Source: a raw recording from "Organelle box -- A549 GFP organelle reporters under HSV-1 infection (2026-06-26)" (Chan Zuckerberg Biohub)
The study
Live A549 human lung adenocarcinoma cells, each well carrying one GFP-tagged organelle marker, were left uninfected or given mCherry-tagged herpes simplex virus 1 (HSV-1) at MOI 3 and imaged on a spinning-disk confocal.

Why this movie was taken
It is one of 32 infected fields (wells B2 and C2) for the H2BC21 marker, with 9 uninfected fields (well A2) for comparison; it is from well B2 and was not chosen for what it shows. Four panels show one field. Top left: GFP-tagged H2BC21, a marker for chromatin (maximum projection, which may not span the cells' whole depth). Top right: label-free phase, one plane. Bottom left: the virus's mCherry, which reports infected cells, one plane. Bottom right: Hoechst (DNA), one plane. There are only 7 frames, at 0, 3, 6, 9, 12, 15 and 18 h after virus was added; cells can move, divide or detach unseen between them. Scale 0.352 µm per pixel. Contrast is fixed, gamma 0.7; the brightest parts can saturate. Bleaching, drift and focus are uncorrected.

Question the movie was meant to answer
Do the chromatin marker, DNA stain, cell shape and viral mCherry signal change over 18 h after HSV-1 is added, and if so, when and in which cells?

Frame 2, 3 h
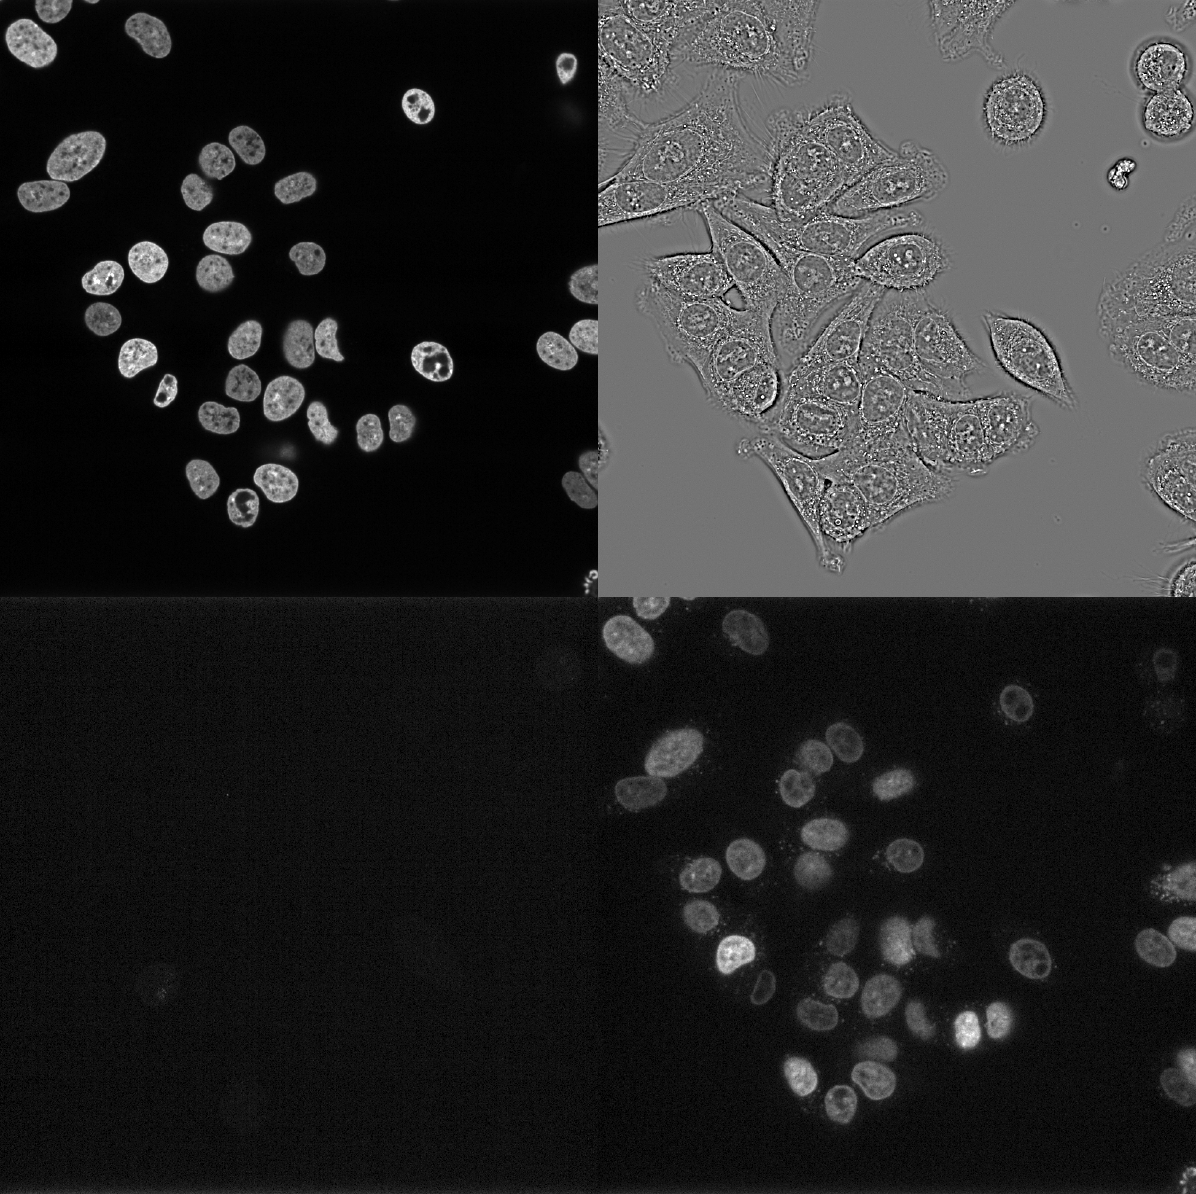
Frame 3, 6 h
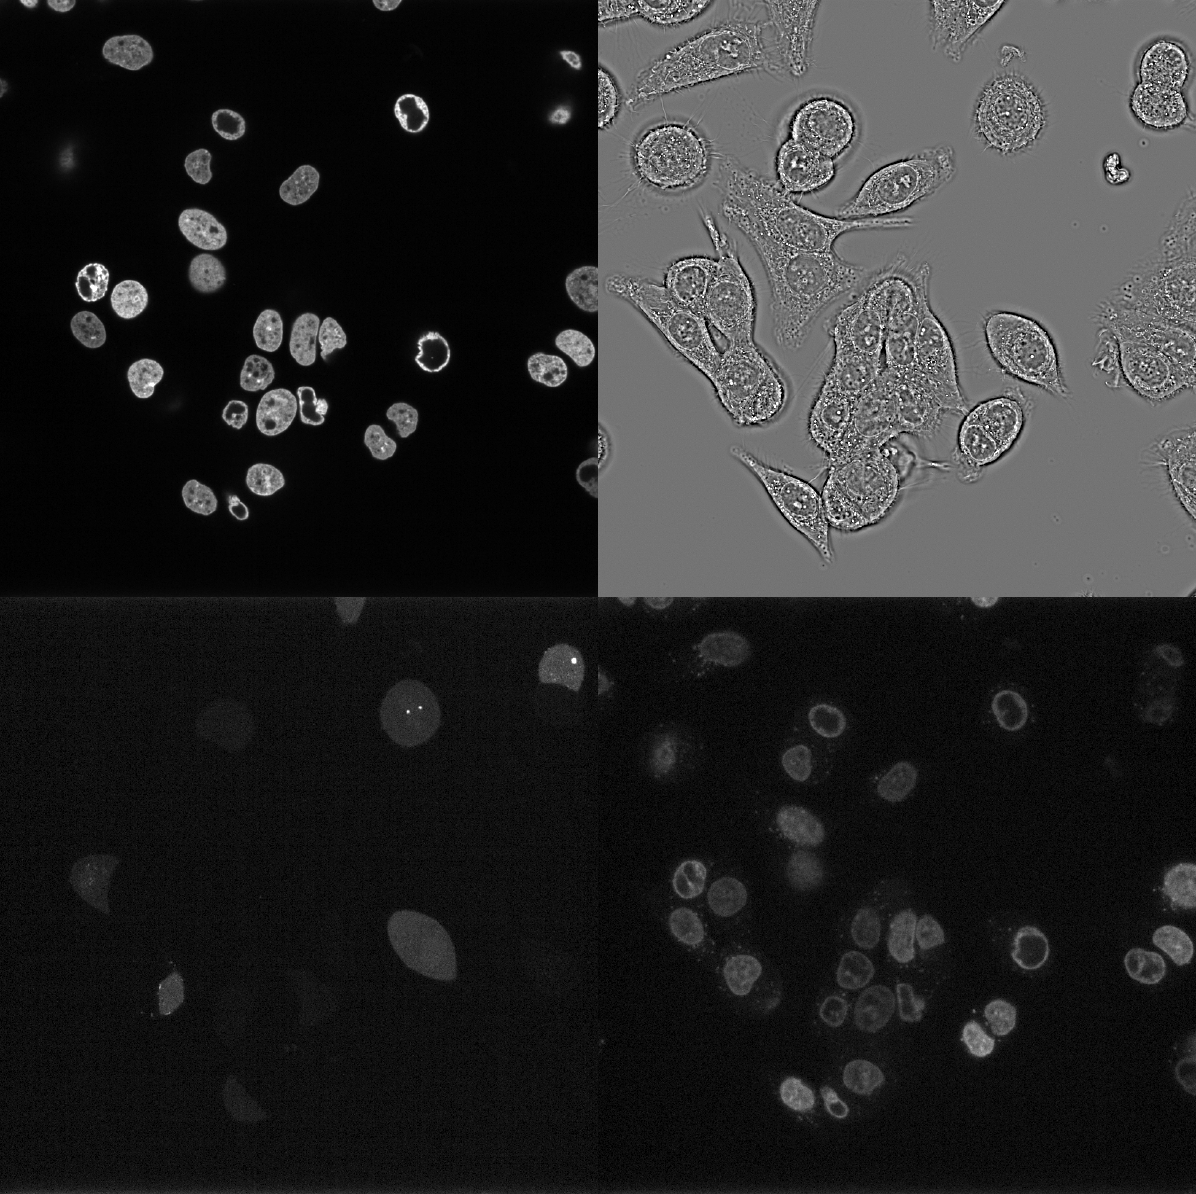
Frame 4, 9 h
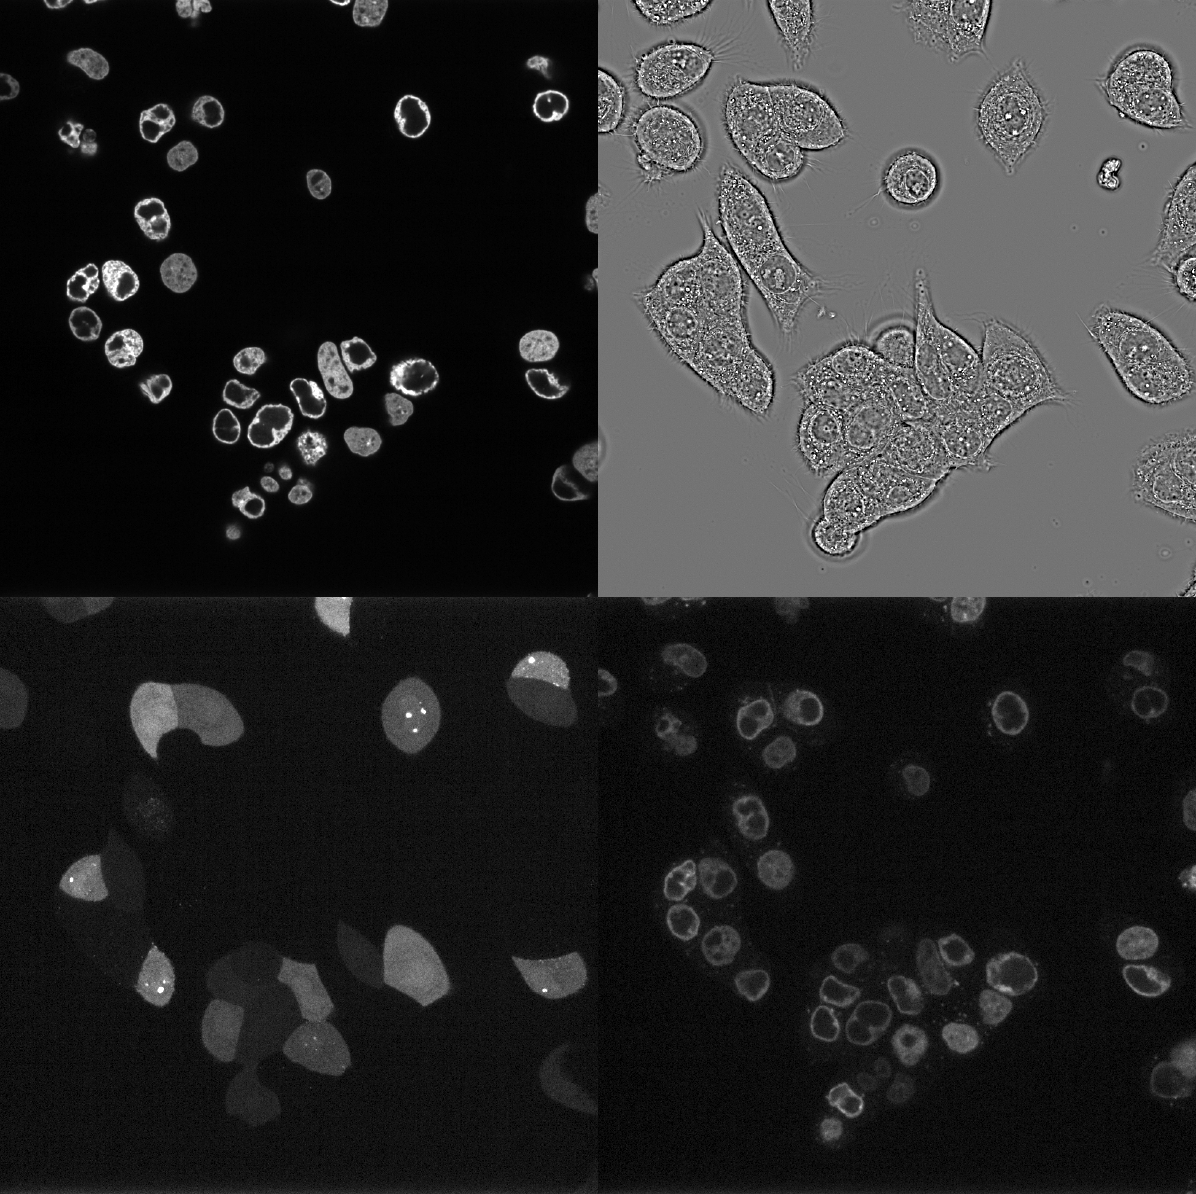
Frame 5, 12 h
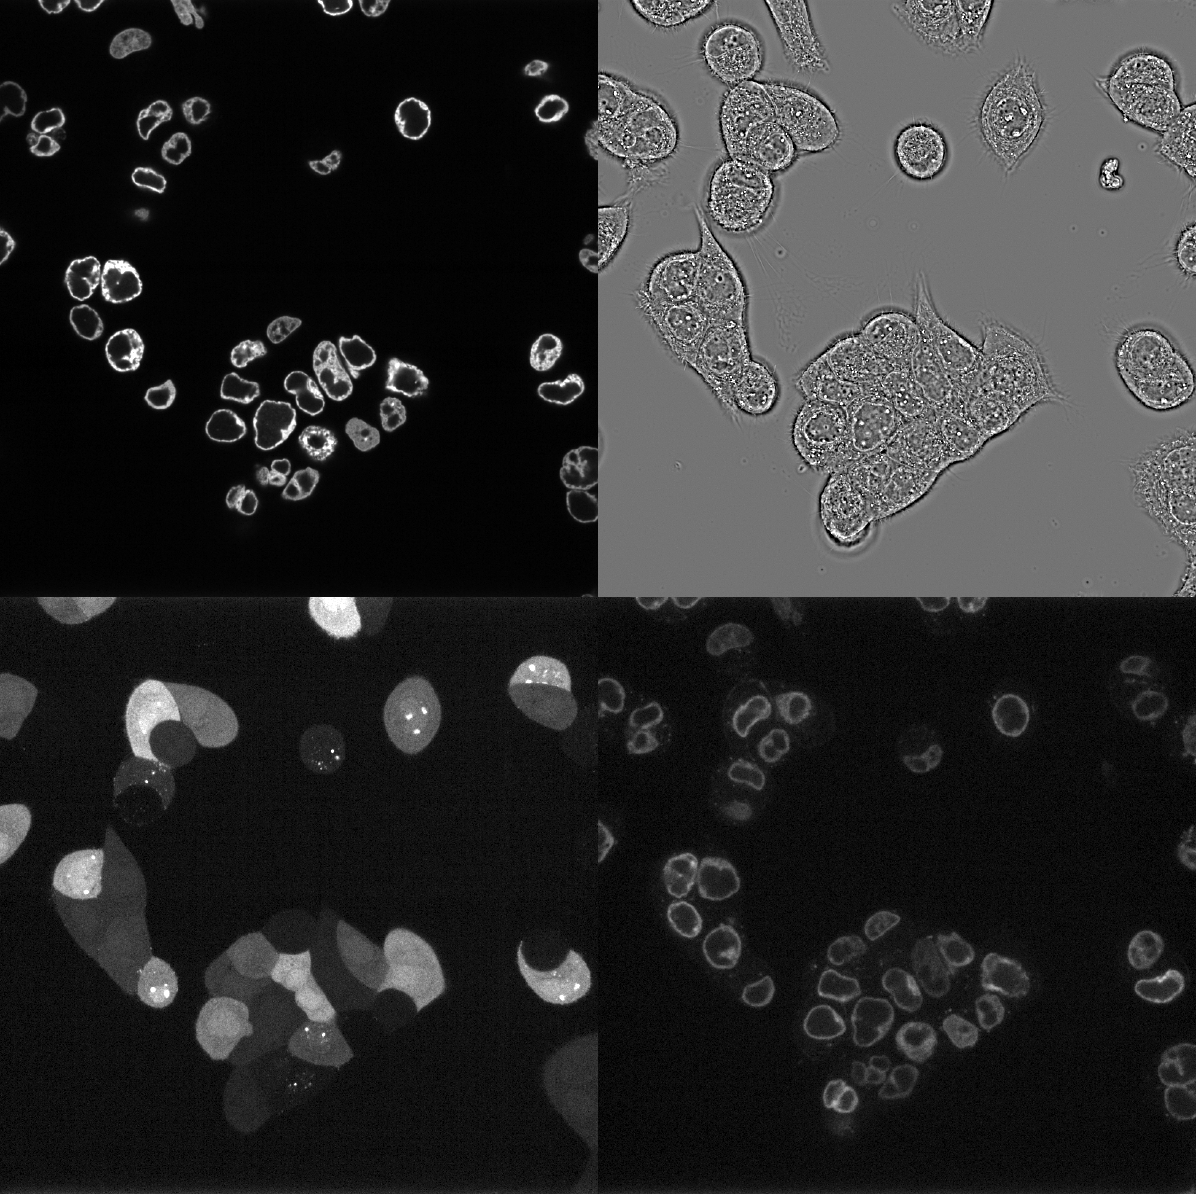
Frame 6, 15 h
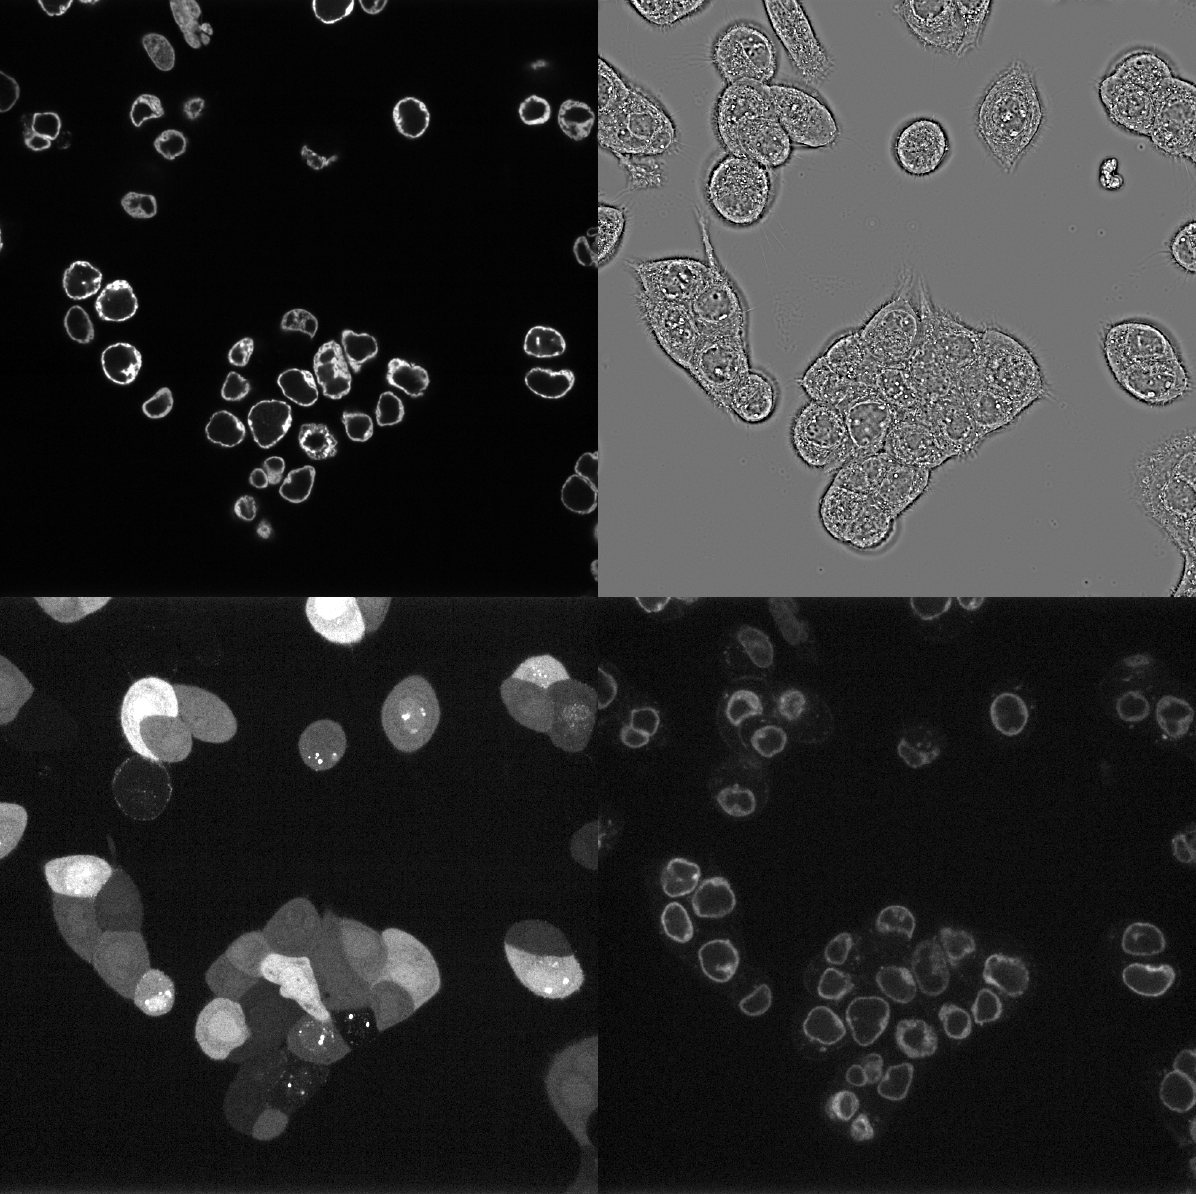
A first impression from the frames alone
Chromatin is hollowed before the viral reporter is detectable in several separate cells. Seen: H2B voids or rims are present while mCherry is at or barely above background, and mCherry becomes clear one frame later. This order recurs in cells starting at different times, so it is not only a feature of early, heavily infected cells. Known: viral replication compartments marginate host chromatin. Inference: the reporter is made late or matures slowly, or these cells reach the nuclear phase with little translation of the tagged protein. Scoring infection by mCherry alone would call these cells uninfected.

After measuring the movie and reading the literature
Does chromatin hollowing precede the viral reporter?
In herpes-infected lung cancer cells, chromatin holes seem to come before the red infection signal when red is judged by eye, but with a more sensitive measurement only 5 of 93 tracked cells showed holes first, too few to separate from the false calls seen in uninfected cells.

Not tested here: the content of the voids, the reporter's promoter, and the order within a 3 h interval. No viral DNA, ICP4 or ICP8 marker is present, so 'replication compartment' is an inference.

HSV-1 compartments push host chromatin to the nuclear rim. The first reader proposed that H2B is hollowed before mCherry can be detected. Hollowing itself is real: most measured nuclei in the four infected fields have large voids by 12-18 h, few in two uninfected fields.

The order depends on how sensitively mCherry is read. With mCherry scored at a level near visual detection (20 units), voids came first in 40 tracked cells, together with mCherry in 58 and after it in 9. With a cutoff just above the uninfected range (2 units) the counts were 5, 60 and 28; requiring larger voids (150 px) gave 0, 46 and 43. The same shift appears in single frames. At 3-6 h, nuclei below 20 units had more voids than time-matched uninfected nuclei (26/285 against 2/112), but nuclei below 2 units did not clearly (8/237 against 2/112, p=0.51). At 10 units the signal is about one pixel-noise SD above background, so dim reporter is easily missed by eye. Neither order is established as biology, and a small excess cannot be excluded with 112 control nuclei.

Of the three named cells, one fits as described. Cell A at 3 h looks blank, but its whole-cell average is 1.96 units above its surroundings, higher than all 420 uninfected positions and all 274 empty positions in its frame; one of 143 infected-well nuclei at 0 h was higher (2.55), so reporter is probable rather than certain. Cell C is faint but measurable at 9-12 h and never becomes bright. Cell B at 9 h has no measurable reporter and two small voids whose size lies within the uninfected range, then brightens at 12 h. A second such cell is in well C2 (C_2_12, x260 y500, 6 h).

Half of reporter-positive nuclei at 3-6 h (36/69) had no void above 80 px, so a general rule that voids come first is contradicted in these fields. Published live imaging reports chromatin displacement concurrent with compartment enlargement, after ICP4 foci appear (PMC6832731), and mCherry onset varying by more than 3 h between cells (PMC5671993).

What remains is two cells with voids before measurable reporter, and one cell with hollow nuclei and little reporter. Late production or slow maturation of the reporter is untested. For scoring, whole-cell background-subtracted mCherry is preferable to judging by eye.

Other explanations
1. A true short lag in a minority of cells (about 40%, compatible with the above). For: B, C_2_12 x260 y500. Against: no significant excess in 237 reporter-negative nuclei. Needs 10-15 min frames and an ICP4/ICP8 marker; cannot be run here.
2. Early voids in mCherry-negative cells are nucleoli or chromatin gaps. For: 58-112 px lies in or near the control tail (95th 73, 98th 128 px). Against: phase-bright bodies, probably nucleoli, do not generally coincide with void contours in A, B and C_2_12 x260 y500 (by eye), and voids become rims by the next frame in A and C_2_12. Likely for many automatic calls; about 15% for A and C_2_12 x260 y500, about 30% for B.
3. Hollowing with little reporter translation. For: C stays at 4-16 units for 9 h while field medians reach 261. Against: fragmented nucleus, rounded cell, n=1. About 15%.
4. mCherry missed by its single plane. Cannot be tested; about 10% for B.
5. Rounding or dying cell rather than replication: B is rounded and its nucleus shrinks from 1329 to 758 px between 6 and 9 h. About 15% for B.

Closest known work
Nearest: PMC6832731 (passages opened). Live EYFP-ICP4 HSV-1 in Vero (Hoechst) and B cells (H2B-ECFP), 5-10 min frames: ICP4 foci at 2 hpi, larger compartment around 4 hpi in Vero, chromatin displaced as compartments expand; marginalisation concurrent with formation of one enlarged compartment. Same: live H2B hollowing. Differs: compartment-marking immediate-early reporter, other cells; ICP4 foci precede the enlarged compartment. Left as new here: only the per-cell comparison of H2B voids with a diffuse mCherry reporter in A549, which gave no established order.
PMC5671993 (passages opened): mCherry onset differs by more than 3 h among Vero cells at MOI 5; detectable from 68 min. Same: asynchronous reporter. Differs: CMV-promoter mCherry-NLS, no chromatin order.
PMC7948757 (passages opened): ICP0/gC dual reporter; ICP0 at 2-3 hpi, gC later; stages vary at one time. No H2B.
PMC5378911, PMC5473834 (abstracts only): marginalised chromatin around replication compartments.

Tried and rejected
First void index rejected: most mCherry-negative hits were blurred, mitotic or overlapping nuclei. Replaced by void area in sharp, convex nuclei (kept 306 of 312 infected nuclei at 3-6 h). Positive control: it finds 74/166 mCherry+ nuclei with >150 px voids at 6-9 h.
First control pooled all times; time-matched and 0 h controls were added.
Raw-data handling: a maximum projection tends to fill voids, so it would miss small ones rather than create them, but the projection may not span the nucleus. mCherry is one plane, so out-of-plane signal may be missed. Reduction to 8 bits, gamma and video coding limit dim mCherry; this favours a false 'voids first' order. Saturation is irrelevant at onset.
Frame offset (-0.9 to +5.1) subtracted. Local-annulus test fails beside bright neighbours (C at 12 h, -24.6; C_2_12, -2.8) and was not used there. Tracking over 3 h may swap cells; control nuclei repeat over time and fields of a well may overlap, so p values are indicative. Checks failed on rounding errors and were rerun.

